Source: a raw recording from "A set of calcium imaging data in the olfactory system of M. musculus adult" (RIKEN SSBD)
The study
In vivo two-photon GCaMP imaging of sensory neuron cell bodies, their axon terminals in glomeruli, and mitral/tufted cells, comparing activity during nasal airflow (natural breathing, artificial sniffing or continuous flow) and during odors at several dilutions.

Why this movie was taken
It is one of many odor recordings; narrow strips were scanned at about 28 Hz to follow single sniff cycles. A living, tracheotomized mouse is imaged in the olfactory bulb; GCaMP3 reports calcium in mitral/tufted cells (dendrites in glomeruli, inferred). Odor: butyric acid 1:100 (inferred from the label), 12 s; artificial sniffing, one cycle per 0.6 s (inferred). Stimulus times were not recorded; onset at about 55 s is inferred from other sampled trials, so the end would be near 67 s. Both panels show the same 489 x 24 µm strip. Top: fluorescence. Bottom: dF/F against 48-53 s; black no change, red to yellow to white increase, blue to cyan decrease. 255 frames, 0.110 s apart, each the mean of 3 scans, cover 48.0-75.9 s of 81 s. Blurred; no motion or bleaching correction.

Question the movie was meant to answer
Does fluorescence change around the odor period, where along the strip, in which direction, and with any relation to the sniff cycle?

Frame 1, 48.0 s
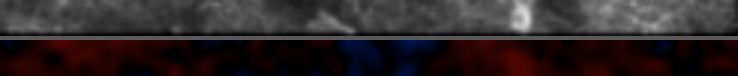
Mitral and tufted cells, the output neurons of the olfactory bulb, are resting between odors here while artificial sniffing probably continues to draw clean air through the nose. Each sends an apical dendrite into a glomerulus, where axons of sensory neurons sharing one receptor type release glutamate onto it. Spikes and synaptic input let calcium into the tuft, and GCaMP3 brightens; periglomerular and granule cells can hold the output cells down through inhibition. The strip crosses mottled, diffusely fluorescent patches, probably dendritic tufts of several glomeruli, separated by dimmer gaps. An oblique bright process may be a dendrite, and one compact, ring-like bright profile could be a tufted cell body, although resting brightness alone does not show activity.

Relative to the 48-53 s baseline, calcium is slightly high over much of the strip and slightly low in a central stretch. These small deviations fit ongoing activity, possibly airflow-driven since sensory neurons can respond to airflow itself, but noise or tissue motion could produce them too, and one frame cannot reveal a rhythm. Butyric acid, expected near 55 s, will test which glomeruli are excited or suppressed, and whether their calcium follows the 0.6 s sniff cycle.

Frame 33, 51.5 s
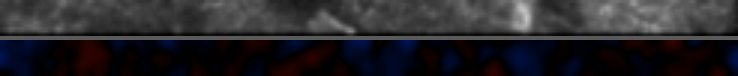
The output neurons are already being paced while no odor is expected: their calcium rises and falls together along the strip about once every 0.6 s, the spacing of the artificial sniffs. Peaks fall near 48.7, 49.2, 49.9, 50.4, 51.0 and troughs midway between them, ending in a low at 51.3-51.4 s from which calcium is just recovering at 51.5 s. The swing averages about 7% of resting fluorescence, larger in the patch beyond the possible tufted cell body and in the farthest tufts than in the tufts just across the oblique process. The central stretch that was low at 48.0 s takes part in every cycle, so its first deficit was not lasting inhibition.

Each draw of clean air probably makes sensory axons release glutamate in many glomeruli at once, and calcium is cleared before the next. In anesthetized mice, sensory axons and output neurons lock to sniffing without odor, partly through mechanosensation (PMC7378796). A tracheotomized animal breathes below the nose, so lung movement need not share this timing, and sideways tissue shifts at this rhythm stay within about 0.1 µm; small depth changes are not excluded. The resting level is therefore probably a driven state, against which an odor response must stand out.

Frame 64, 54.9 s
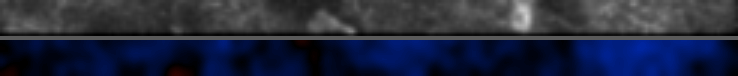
The output neurons keep following the sniff cycle, with no odor excitation yet, and the broad calcium dip at 54.9 s is the trough of another cycle rather than a new suppression. Peaks recur near 52.3, 52.9, 53.4, 54.1 and 54.7 s, and lows fall between them, at 53.8, 54.4 and 54.9-55.0 s. Nearly the whole strip takes part, so inhalations of clean air are probably still releasing sensory glutamate in many glomeruli at once.

This trough is somewhat deeper than its predecessors, most of all in the glomerular patch beyond the possible tufted cell body, where each peak since 53.4 s has been lower than the last. The central stretch is high at 53.4-54.2 s before joining the fall, and the cell body stays near baseline. A slow loss of airflow drive, a spontaneous lull or modest local inhibition could lower the patch's average, and a small focus shift remains possible. Because the fall begins before the inferred 55 s onset and fits the running rhythm, it gives no reason to invoke odor-evoked inhibition.

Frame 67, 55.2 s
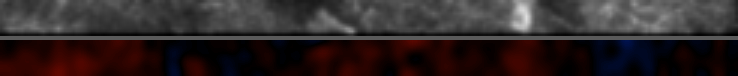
Output-neuron calcium rebounds along nearly the whole strip within about 0.3 s, on schedule for the next sniff. The trough still holds in most tufts at 55.0 s. By 55.1 s calcium is slightly above baseline in the glomerular patch farthest from the possible tufted cell body and in that cell body itself, and by 55.2 s the central stretch follows. The patch just beyond the cell body, where the trough was deepest, recovers only to slightly below baseline.

The inhalation probably drives sensory axons to release glutamate in many glomeruli at once, as on the preceding cycles, and tuft calcium then decays until the next. This peak is no larger than those before it, so nothing here yet marks butyric acid. The lagging patch shows that its average level has drifted down while its rhythm continues, perhaps through weaker input or some local inhibition. A growing, glomerulus-specific increase beyond the sniff swing would be better evidence of an odor response.

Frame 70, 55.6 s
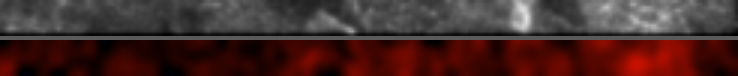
Output neurons across nearly the whole strip show an abrupt calcium rise, strongest in the glomerular patch just beyond the possible tufted cell body. Calcium first sinks to the expected sniff trough near 55.5 s, then swings well above baseline by 55.6 s as fine processes in the patch brighten. Its calcium is about 15-18% above rest, against 5-11% in the cell body and the other tufts.

The upswing starts from the normal trough, so it probably belongs to the next inhalation, but it is already as large as or larger than a usual clean-air peak. That inhalation may be the first to carry butyric acid, making sensory axons release more glutamate together; the resulting depolarization and spikes would admit calcium faster than it is cleared. The patch that had drifted lowest now leads in size, so its earlier decline did not mean its glomerulus was insensitive. Still, this is a single frame, and the near-simultaneous rise, even in the dim gaps, could include out-of-focus neuropil signal or a focus shift. Repeated, growing peaks would support odor-driven excitation.

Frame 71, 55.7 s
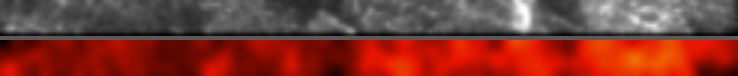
Output neurons are now strongly excited: within about 0.1 s calcium climbs far above the sniff peaks seen before, so the 55.6 s rise was no single-frame fluctuation. The glomerular patch beyond the possible tufted cell body is still the most excited, at nearly 40% above rest, with its fine processes brightening. The cell body and the stretch between it and the oblique process have nearly caught up, while tufts on the far side of that process rise about half as much and unevenly, and a spot near its end rises least.

This graded pattern, on the rising phase of a sniff, favours butyric acid arriving on an inhalation: sensory axons probably release a synchronous burst of glutamate, most strongly in glomeruli whose receptors bind the odor, and spiking spreads calcium through tufts and somata. A uniform focus shift explains it less well, though the rise in the dim gap beside the cell body may be out-of-focus neuropil. GCaMP3 lags spiking, so firing probably began earlier. The patch leads in size; its head start in time is too small for this sampling to establish.

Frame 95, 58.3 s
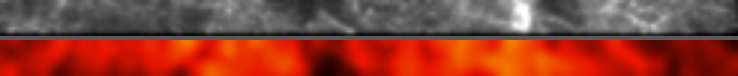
The output neurons build to a peak and then partly lose their excitation while butyric acid is probably still flowing, and the sniff rhythm rides on this envelope throughout. Calcium peaks near 55.9, 56.4, 57.0, 57.6 and 58.2 s and dips between, on the same 0.6 s timing as before the odor. The patch beyond the possible tufted cell body is highest at 56.4 s, the cell body at about 56.9-57.0 s, and the tufts just across the oblique process only at 57.6-57.7 s. The cell body overtakes the patch, to over 80% above rest, probably because calcium from repeated spiking accumulates faster than it is cleared; the spread around it may include its dendrites or optical blur. The spot by the oblique process rises least.

From 57.4 s the responses diverge. The patch falls furthest, with its far edge only weakly raised by 58.3 s. The cell body declines but stays high, and tufts across the oblique process remain above their 55.7 s level. Such uneven decay could reflect sensory-neuron adaptation or inhibition by periglomerular and granule cells, differing between glomeruli. The odor thus seems to lift calcium over many sniffs while each inhalation still renews it.

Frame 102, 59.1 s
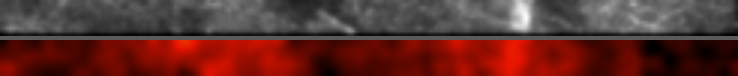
The output neurons continue to follow the sniff rhythm on top of their fading odor response. Calcium drops from 58.3 s to a low near 58.5-58.6 s, recovers over most of the strip by 58.8-58.9 s, then falls again to 59.1-59.2 s. This is the same 0.6 s cycle, with unchanged timing, that ran before the odor, as expected if each inhalation renews glutamate release from sensory axons. The strip-wide swing is now about 9% of resting fluorescence, only modestly larger than before odor, so butyric acid has mainly raised the level on which the rhythm rides.

The glomerular patch beyond the possible tufted cell body nearly reaches baseline in its far part at each trough, whereas the cell body and the tufts across the oblique process stay raised. The second trough is deeper than the first in most tufts, so the slower decline continues, perhaps through adaptation or inhibition. Sideways tissue displacement at the sniff rate is too small, about 0.1 µm or less, to account easily for the swings, although small depth movements remain possible.

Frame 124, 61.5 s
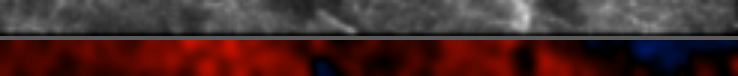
The output neurons hold a waning, glomerulus-specific excitation while butyric acid is probably still present, and each sniff keeps lifting and dropping it. Calcium peaks near 59.4, 60.1, 60.7 and 61.3 s and dips near 59.8, 60.4, 61.0 and 61.5 s, as expected if each inhalation renews sensory glutamate release. Tufts just across the oblique process stay above baseline through whole cycles.

In the patch beyond the possible tufted cell body, calcium falls slightly below baseline only around troughs, from 59.8 s on, and most of the patch returns above it at each peak. Its average over a cycle is close to baseline, so this glomerulus has lost nearly all its odor response but is not lastingly suppressed. Sensory adaptation alone could do this; periglomerular or granule-cell inhibition may add to it.

The possible cell body's core follows the same cycle around a falling average and is near baseline at several troughs, while its flanks stay raised. Its profile also narrows to a crescent. Either this strongly responding cell, bright at rest, is losing calcium faster than the neuropil around it, or a small depth shift contributes.

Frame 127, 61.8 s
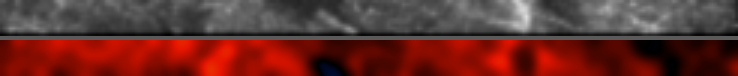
Most output-neuron tufts are being re-excited within a single sniff, so the 61.5 s low was partly a trough in a rhythm rather than simply the waning of the response. Calcium rises little by 61.6 s, then clearly through 61.7 and 61.8 s, most strongly in the tufts across the oblique process. The earlier troughs at 58.5, 59.1 and 60.3 s and peaks near 58.9, 59.5 and 60.7 s, projected forward at 0.6 s, predict this low and rise, which strengthens the case for sniff locking. Inhalation is probably still renewing glutamate release from sensory axons.

The patch beyond the possible tufted cell body climbs from below baseline only to about baseline or slightly above, so its suppression is not constant; weak input or stronger local inhibition could keep its ceiling low. The cell body's core recovers slightly, less than its flanks. A spot beside the oblique process stays below baseline, perhaps because that process has shifted, and rhythmic tissue movement could still contribute to the strip-wide swing.

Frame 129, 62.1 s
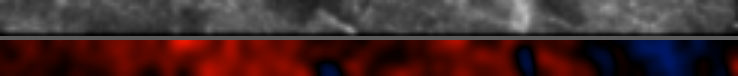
The output neurons lose the calcium gained on the last sniff, completing another cycle of the rhythm. Calcium slips slightly by 62.0 s and drops faster by 62.1 s, about 0.6 s after the 61.5 s low, where the earlier spacing predicted a trough. Between inhalations, sensory axons probably release less glutamate, so tuft calcium is cleared faster than it enters.

The glomeruli keep their different floors: tufts just across the oblique process stay above baseline, those farthest from it return much closer to baseline, and much of the patch beyond the possible tufted cell body goes below it. Weak input plus local inhibition could explain this recurrent undershoot, which still spares part of that patch.

The cell body's core dips to or just below baseline while its flanks stay raised, but its crescent also blurs and dims, so a small depth shift may contribute. Breathing movement is a less likely source of the rhythm: in a tracheotomized animal the lungs bypass the nose and need not keep time with the artificial sniffs, and sideways shifts at this rate stay near or below 0.1 µm.

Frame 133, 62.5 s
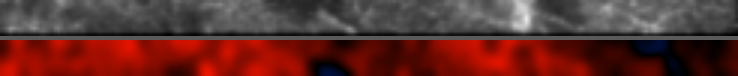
The output neurons are excited again on the next sniff, giving another rise at the roughly 0.6 s spacing and further support for sniff-locked calcium. The trough lasts until 62.2 s, when the patch beyond the possible tufted cell body is at its lowest. Recovery starts there by 62.3 s, and the tufts farthest across the oblique process make their largest jump by 62.4 s. Calcium then levels off by 62.5 s. With 0.1 s sampling, this apparent order is only a hint of different input timing.

Fresh sensory glutamate probably drives the rise, but its effect differs between glomeruli. The farthest tufts swing from near baseline to clearly raised, whereas the patch beyond the cell body barely exceeds baseline and keeps a small low area, consistent with weak input or stronger inhibition.

The cell body's core returns slightly above baseline as its crescent sharpens, so refocusing may contribute. The low spot beside the oblique process hardly follows the cycle, which favours a lasting displacement over rhythmic inhibition.

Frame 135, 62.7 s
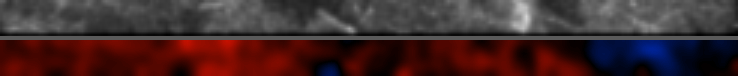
The output neurons enter the falling phase of another sniff cycle: calcium drops from its 62.5 s plateau by 62.6 s and further by 62.7 s, about 0.6 s after the previous fall. As sensory glutamate release wanes between inhalations, clearance probably outpaces calcium entry.

The glomerular patch beyond the possible tufted cell body and the tufts farthest across the oblique process lose similar amounts, while those just across the process lose about half as much. Only the patch goes below baseline, because it starts from the lowest level: its small low area enlarges by 62.6 s and covers most of it by 62.7 s. The glomeruli thus share the sniff-driven swing but differ in the odor-driven level beneath it, as expected if the patch's receptors have adapted most or its tufts receive more periglomerular or granule-cell inhibition.

The cell body's core falls back to about baseline with its flanks still raised. The low spot beside the oblique process barely follows the cycle, as expected of a displacement or of a process that carries little calcium signal.

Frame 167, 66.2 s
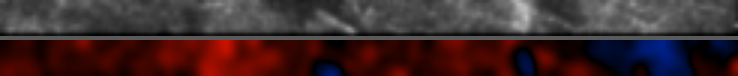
The output neurons settle into a weak, glomerulus-specific excitation while butyric acid is probably still present, and the sniff rhythm continues without a break. Calcium peaks near 63.0, 63.6, 64.3, 64.9, 65.5 and 66.1 s and dips midway between, so each inhalation probably still renews sensory glutamate release.

Averaged over a cycle, tufts just across the oblique process stay clearly raised, dipping slightly near 64 s and recovering. The farthest tufts drift down, touching baseline only at troughs, and regain a little by 66 s. Sustained receptor input probably maintains the first group, while adaptation or inhibition reduces the other. The patch beyond the possible tufted cell body averages close to baseline: most of it is slightly raised at each peak and low at each trough. It therefore keeps its airflow-paced swing with almost no remaining odor excitation, rather than being held down throughout.

The cell body's core also cycles, sinking below baseline at troughs from about 63.9 s and returning to or slightly above it at peaks between raised flanks. Its slow decline could be a real loss of calcium in this cell or a small depth shift that thins its crescent.

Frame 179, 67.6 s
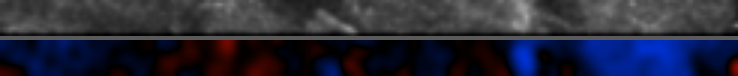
The output neurons lose most of their remaining excitation by 67.6 s, shortly after the inferred end of butyric acid. Until then they still cycle: calcium rises nearly everywhere at 66.7 s, when the patch beyond the possible tufted cell body comes close to baseline, then falls at 66.9 s. Projecting the 62.5 s peak and 62.1-62.2 s trough forward at 0.6 s predicts both, so the rhythm probably lasted into late odor.

The same timing predicts a trough near 67.5 s, but this one is deeper than at 66.9 s. The farthest tufts across the oblique process fall below baseline, the nearer ones keep only patches of excitation, and the patch beyond the cell body becomes broadly low. Withdrawn odor drive, perhaps with lingering inhibition, could add to the trough. The cell body's crescent also dims and its flanks lose their excess, so tissue movement may contribute. Recovery on the next sniff would separate a trough from lasting offset suppression.

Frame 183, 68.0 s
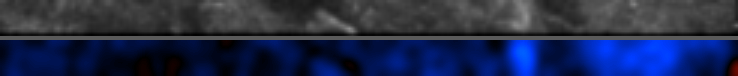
The output neurons do not regain calcium on the next expected sniff: projecting the earlier rhythm predicts a rise toward about 67.9 s, but most tufts keep sinking. The 67.6 s low was therefore not just an ordinary trough. The tufts just across the oblique process lose their last patches of excitation by 67.9 s, the central stretch slips below baseline by then, and by 68.0 s nearly the whole strip is below it. Only the farthest tufts move back toward baseline, at 67.8-67.9 s, before falling again, perhaps the remnant of a weak inhalation response.

Loss of butyric acid has probably removed the drive holding the tufts up, while lingering periglomerular or granule-cell inhibition could push calcium below its pre-odor level. The patch beyond the possible tufted cell body deepens further, consistent with this. The cell body's core also deepens as its crescent dims, so focus drift, with some bleaching, may exaggerate the undershoot. One missed peak does not show that sniff-driven activity has stopped.

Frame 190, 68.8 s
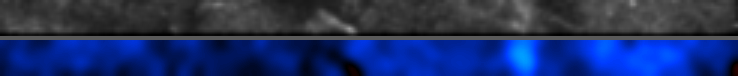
The output neurons remain below their pre-odor calcium level, but the tufts farthest across the oblique process still cycle. They sink at 68.1-68.2 s, return partway to baseline by 68.4-68.5 s, then sink again by 68.7-68.8 s. The earlier 0.6 s spacing, projected forward, predicts these lows and the rise between them, so the partial recovery at 67.8-67.9 s was probably a weak sniff peak. Airflow without odor probably still makes sensory axons release some glutamate there.

The central stretch follows the cycle poorly and becomes more evenly depressed, while the patch beyond the possible tufted cell body stays strongly low throughout, its former sniff swing almost gone. Sensory axons adapted by 12 s of odor, and so responding less to airflow, would lower both the level and the swing; lingering periglomerular or granule-cell inhibition is an alternative. The cell body's core also deepens. Tissue around the oblique process has settled about 0.3 µm from its earlier position, which accounts for the low and slightly raised areas flanking it, but not readily for a deficit spread across the strip.

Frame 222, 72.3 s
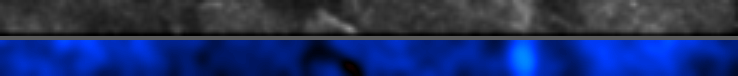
The output neurons hold a steady, uneven calcium deficit for several seconds after the inferred odor end, and their sniff rhythm persists but is much weaker. Small peaks continue at the 0.6 s spacing, averaging about 2% of resting fluorescence against 7% before odor. The patch beyond the possible tufted cell body, which swung most at rest, stays the lowest tuft region and shows the largest loss of rhythm, easing slightly after 70 s. The farthest tufts are also clearly low, whereas those just across the oblique process, excited longest, remain closest to baseline.

Artificial sniffing presumably continues, so each inhalation now seems to excite the tufts less. Reduced sensory drive after adaptation would explain both the lower level and the smaller rhythm; in mice, habituation after 30 s of odor arises mainly in the sensory neurons (PMC4585128). Inhibition that outlasts the odor could do the same. Bleaching alone should deepen steadily, and the deficit does not.

The cell body's core stays deeply low, about 30% below rest, without sideways displacement. The same deficit follows odor in repeat trials of this field, which favours a real calcium fall in this cell or a reproducible depth shift over chance drift.

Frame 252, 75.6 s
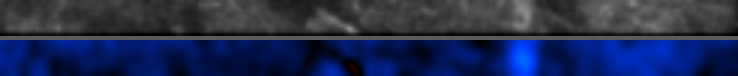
The output neurons begin a partial recovery: their sniff rhythm grows again, and the calcium deficit eases in some tufts. The 0.6 s swing averages about 3% of resting fluorescence, up from about 2% in the preceding seconds but still half the pre-odor size, with peaks near 72.7, 73.3, 73.9, 74.5 and 75.1 s. The timing matches the earlier cycles, so inhalations are probably regaining their ability to release sensory glutamate.

Averaged over whole cycles, the central stretch recovers most, from about 15% to 10% below rest, and the farthest tufts slightly. Their near-normal appearance around 75.0 s is partly a sniff peak, since they fall again by 75.3-75.4 s. The patch beyond the possible tufted cell body stays about 20% low. Sensory neurons recovering from adaptation would restore both rhythm and level; waning periglomerular or granule-cell inhibition is also possible. Bleaching cannot explain a reversal.

The cell body's core eases only slightly and remains the lowest spot. The end of the oblique process stays slightly raised, probably because the process remains displaced.

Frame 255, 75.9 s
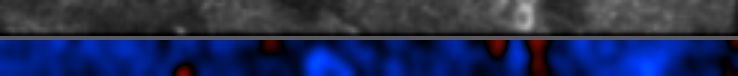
Tissue movement, rather than a new wave of output-neuron activity, dominates this last interval. Between 75.6 and 75.8 s the tissue jumps sideways by about 0.5 µm, probably with a change of depth: the possible tufted cell body sharpens from a crescent into a closed ring, while the oblique process fades and a small bright profile appears among the tufts across from it. Apparent calcium rises beside the cell body and at the new profile, but falls along the process; such opposite, structure-bound changes fit a shift in imaging depth or position, probably from breathing, pulse or brain motion.

The cell body's deep core deficit shrinks as the ring returns, so its brightness depends partly on the plane imaged; this does not settle how much of the earlier deficit was a true calcium fall. Larger tufts change little: the farthest ones and the patch beyond the cell body stay below baseline. The central stretch comes closer to baseline in places, partly because a sniff peak is due near 75.7 s. The jump is a single event, unlike the small regular calcium swings, whose sideways displacement is several times smaller, so it does not by itself cast doubt on the sniff rhythm.

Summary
Mitral and tufted cells receive sensory glutamate in glomerular tufts, where each inhalation can renew their drive and local inhibition can oppose it. GCaMP3 reports the resulting calcium, with a lag. A 0.6 s rhythm runs through the movie, starting well before odor: from 48 to 55.5 s calcium swings about 7% around rest, largest in the patch beyond the possible tufted cell body. Calcium then rises across nearly the whole strip at 55.6-55.7 s, near the inferred butyric acid onset, and peaks at 56.4-57.7 s depending on the region. Excitation wanes unevenly: by 60 s the leading patch averages close to baseline, dipping below it at sniff troughs, while tufts just across the oblique process stay raised until about 67.7 s. The rhythm keeps its timing through the odor at about 9%. At 67.6-68.0 s, around the inferred offset, nearly all tufts sink below baseline, and the rhythm shrinks to about 2%. It regrows to about 3% after 72 s as some tufts recover; a 0.5 µm tissue jump at 75.7-75.8 s disturbs the end. Adaptation and inhibition are probable causes, not observed ones.

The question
The movie answers most of it. Fluorescence rises around the inferred odor onset (compare 48.0 with 55.7 s) over most of the strip, strongest initially beyond the possible cell body. Later, level differs by place: near baseline in that patch, raised across the oblique process. After 67.6 s nearly all of the strip is below baseline. The relation to the sniff cycle is clear: a 0.60 s period, present without odor, with the same phase before, during and after it. Sideways movement at that rate is only about 0.1 µm or less, and lung breathing bypasses the nose in a tracheotomized mouse, so a neural origin is likely, although depth movement is not excluded. Three other trials of this field show the same resting rhythm, onset rise, late deficit and shrunken rhythm. Their pre-odor fluorescence is not lower in later trials, which argues against bleaching as the cause of the deficit. No sniff or stimulus record exists, so sniff phase and exact odor times stay inferred.

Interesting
1. The resting tufts already follow the sniffs, and after odor both their level and their rhythm drop together. Rest may be a state driven by airflow, which adapted sensory neurons can no longer sustain; lingering inhibition is the alternative. Confidence is high for the observation, moderate for reduced drive. Stopping the airflow before odor, and imaging sensory axons, would test this.

2. The patch that rises most at first loses its odor response fastest, yet keeps its full sniff swing until offset. Odor drive and airflow-paced drive may therefore change separately, through receptor adaptation or local inhibition. Confidence is moderate for the pattern, low for the mechanism: in one repeat trial the patch stayed raised several seconds longer. Sensory-axon imaging and local GABA-receptor block could separate these.

3. The possible cell body responds most, to over 80% above rest, then ends about 30% below it, deeper than its surroundings, in all four trials. It may be a tonically active cell that falls silent, or a reproducible depth shift. Confidence is low, since its ring returned when the tissue jumped. Volume imaging or a calcium-insensitive fluorophore would decide.

